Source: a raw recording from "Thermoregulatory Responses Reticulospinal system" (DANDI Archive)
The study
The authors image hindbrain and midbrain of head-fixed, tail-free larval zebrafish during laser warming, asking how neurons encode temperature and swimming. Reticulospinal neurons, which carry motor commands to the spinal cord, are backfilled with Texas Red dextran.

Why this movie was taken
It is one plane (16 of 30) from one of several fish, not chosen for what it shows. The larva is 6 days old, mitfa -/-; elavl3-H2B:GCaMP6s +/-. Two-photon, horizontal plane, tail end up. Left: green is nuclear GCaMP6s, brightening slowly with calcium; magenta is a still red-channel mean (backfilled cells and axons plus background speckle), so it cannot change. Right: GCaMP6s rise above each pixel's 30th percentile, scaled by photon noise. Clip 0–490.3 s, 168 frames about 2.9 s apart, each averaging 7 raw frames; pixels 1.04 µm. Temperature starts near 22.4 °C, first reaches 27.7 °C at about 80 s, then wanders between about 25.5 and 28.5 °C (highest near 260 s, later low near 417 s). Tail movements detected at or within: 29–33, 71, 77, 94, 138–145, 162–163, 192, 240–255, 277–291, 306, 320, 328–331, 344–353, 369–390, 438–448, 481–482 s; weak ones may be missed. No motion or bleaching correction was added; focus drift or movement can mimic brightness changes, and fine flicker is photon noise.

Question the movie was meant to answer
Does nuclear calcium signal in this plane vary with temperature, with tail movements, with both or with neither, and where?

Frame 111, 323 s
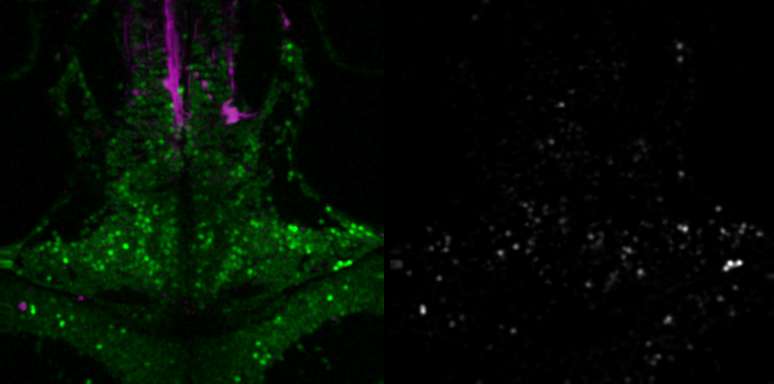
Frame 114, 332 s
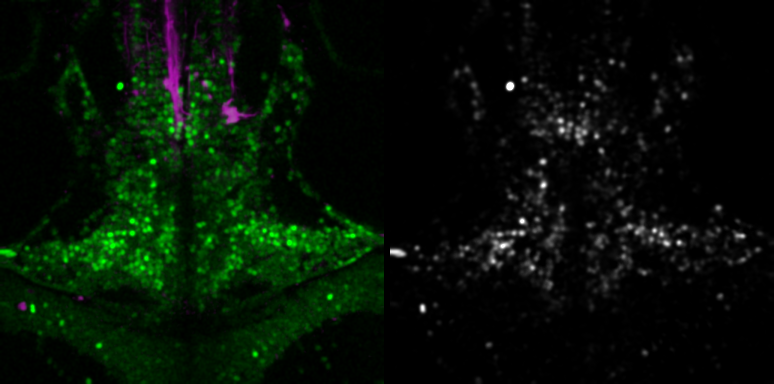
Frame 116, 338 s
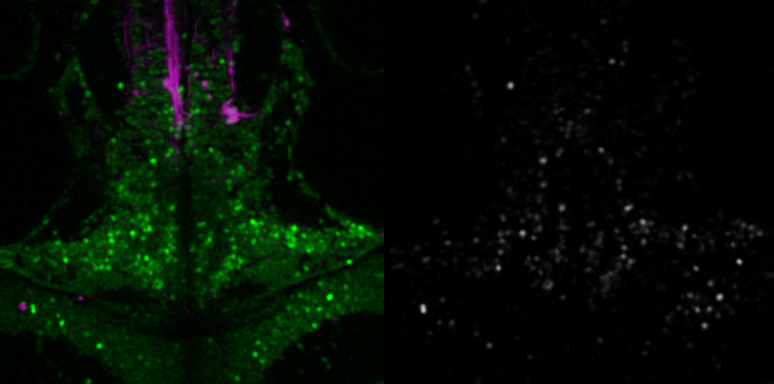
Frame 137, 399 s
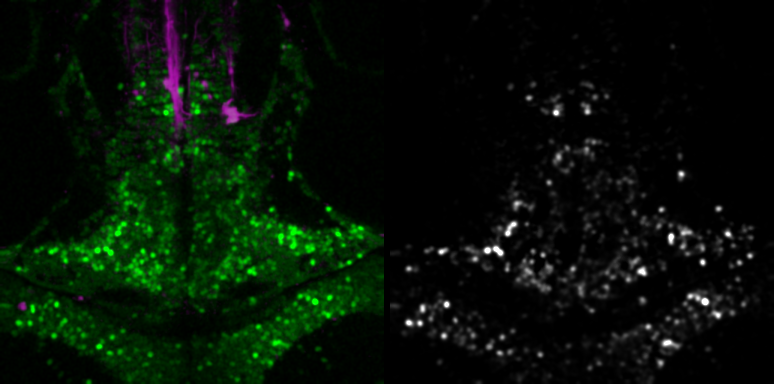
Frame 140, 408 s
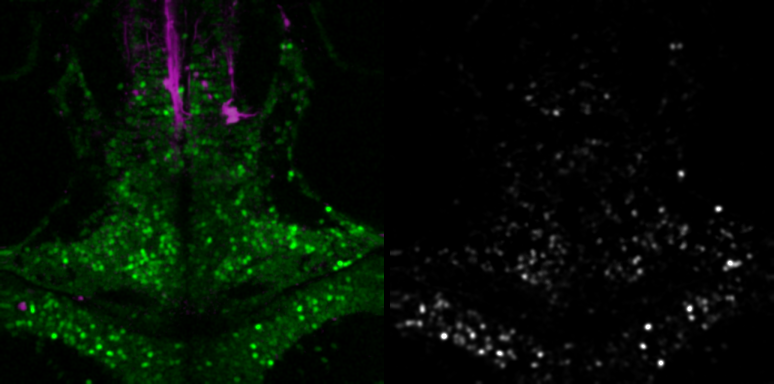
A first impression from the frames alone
A recurrently active nucleus touches the identified reticulospinal neuron. Seen: one nucleus at this position is bright at 279 s, within a swim period, faint at 390 s, and bright again at 476-484 s, beginning before the 481-482 s movement. It is dim by 490 s. It was noted only at the end; the earlier recurrence makes it more credible as one cell. Inference: if this is the backfilled cell's own nucleus, it is direct activity from an identified output neuron, selective for some swims and absent in others. It may instead be a neighbour.

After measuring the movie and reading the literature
Flashing nucleus beside dye-filled neuron tracks focus-like shifts
A nucleus at the edge of one dye-filled motor-command neuron lights up in seven episodes, five of them when the whole image changes as if it had slipped slightly in depth. Because the neuron contains another nucleus-like body that fades at those times, the flashes cannot be read as that neuron's activity during chosen swims.

Two decisive tests cannot be run. No depth stack or time-resolved red channel is available, so neither the nucleus's depth nor the plane's movement can be measured. What follows is one cell in one movie.

The flashes are real. A compact spot at the headward edge of the filled soma brightens in seven episodes after 70 s, about four-fold at 276 s and five-fold at 484 s, with the last rise under way by 476 s, before the 481 s movement. It returns to the same place to within about 1.6 µm.

The proposed reading does not hold. The filled soma contains a dim, nucleus-sized green body 11 µm away. Dye bleed-through is unlikely there but not excluded, because the red is saturated. This body fades when the spot brightens (r=-0.54, 0 of 128 circular shifts as negative).

The opposition is not private to these two. Three remote regions each carry, as their leading component and without reference to the soma, a time course that follows the spot (r=0.61-0.72) and opposes the body. About a third of 529 nucleus-like spots share it, nearly equally up and down, against 0.4% by chance, and it is unrelated to swimming. I infer a small depth or tilt shift of the imaging plane. Five of seven bright episodes fall in the shifted state.

Several measurements cut against shift as the whole cause. Only 6-7 of 13 shift episodes show the spot, and two bright episodes occur without one. The shift explains 43% of variance. At 120-132 s the shift was as strong as at 484 s and the spot far dimmer. The excess at 476-484 s beats 96% of 23 comparable nuclei. Left-right tissue expansion, which might have confirmed a shift, does not follow it. Genuine calcium activity is therefore likely as well.

Swim selectivity is weak. The spot is bright after 7 of 22 swim onsets, and in six of these it was already bright. Of the 15 silent onsets, 13 came in the unshifted state, when the nucleus may be out of view. A swim link seen after shift correction (p=0.008) vanishes when surrounding signal is removed (p=0.45), though medians after swims are somewhat higher.

The spot straddles the dye's edge and the headward lobe could be a second filled cell, so identity is open; a neighbour above or below is the simplest reading.

The source paper, PMC10310322, reports that most backfilled neurons were behaviour-driven and that scans were stabilised against heating-induced expansion. The passages read do not describe this cell. Axial-shift artefacts are known (PMC7318612). Two of five other fish show a clear two-way component of this kind. What remains is a caution: compare brightness with a focus measure before assigning activity to a neuron.

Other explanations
1. The filled neuron's own nucleus: about 0.08. For: about half the spot lies over dye. Against: a nucleus-sized green body sits in the main soma at x=231, y=111, 11 px away, with the opposite trace. Bleed-through of dye is unlikely, not excluded: dendrite and axon (0.029, 0.020; surround 0.046, 0.051) and saturated midline bundle (0.090; surround 0.108) show no excess green, but two thinner dye spots do (0.140 against 0.104; 0.119 against 0.096), perhaps because nuclei lie beside them, and saturation hides the soma's true dye level. 
2. A second filled cell forming the headward dye lobe: about 0.08. For: red dips slightly near y=116 and is saturated again at y=118-120, where averaged green has a second lobe. 
3. A swim-driven neighbour: raw r=0.25 (p=0.13); after removing the axis 0.31 (p=0.008); after also removing surrounding signal 0.10 (p=0.45). In the unshifted state the spot is higher after swims (median 0.33 against -0.05), and within shift episodes too (2.2 against 1.1). A weak swim link is not excluded. 
4. Temperature: r=0.29 (p=0.45), residual 0.13 (p=0.64). 
5. Lateral drift: local shifts of about 1 px after 70 s and the spot survives registration, but residual tailward-headward shift follows the axis (r=0.31, 6 of 128 nulls as extreme; midbrain 0.42, 0 of 128), so tilt may be part of the shift. 
6. A widespread brain state with opposing groups of cells instead of a shift: about 0.1; the geometry test leaves it open.

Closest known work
Nearest opened: PMC7318612 (passages): axial shifts of a few micrometres in two-photon movies brighten or dim small structures and distort correlation with locomotion; the same kind of artefact, but in mouse synapses, and it says cell bodies are less affected. PMC10310322 (opened): the same dataset; population classes of backfilled neurons, mostly behaviour-driven, no such single cell in the passages read. PMC7618495 (opened, passages): reticulospinal calcium over many swim types, with functionally diverse cells, so swim-selective reticulospinal activity is already known. PMC10545542 (abstract only): V2a reticulospinal recruitment in forward swimming. Left as new: only the local caution that this plane has a strong shift-like axis affecting about a third of its nucleus-like spots.

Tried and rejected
Swim selectivity: 7 of 22 onsets, 6 of them already bright before. Swim correlation after shift correction (p=0.008) vanished once surrounding signal was removed. Temperature: nothing beyond chance. Tissue expansion as a geometric check of the shift: null. The first 70 s were left out because the image drifts about 4 px. PMC10361719 was a wrong guess at the source paper, an unrelated HIV paper. Processing: each frame averages 7 raw frames, which blurs timing to about 3 s; smoothing and the dye's saturated display blur edges; the still red mean cannot show whether the dye moved. These cannot create a spot recurring at one place, but uncorrected depth change in single-plane data can, and the right panel's baseline subtraction makes it look like activity.

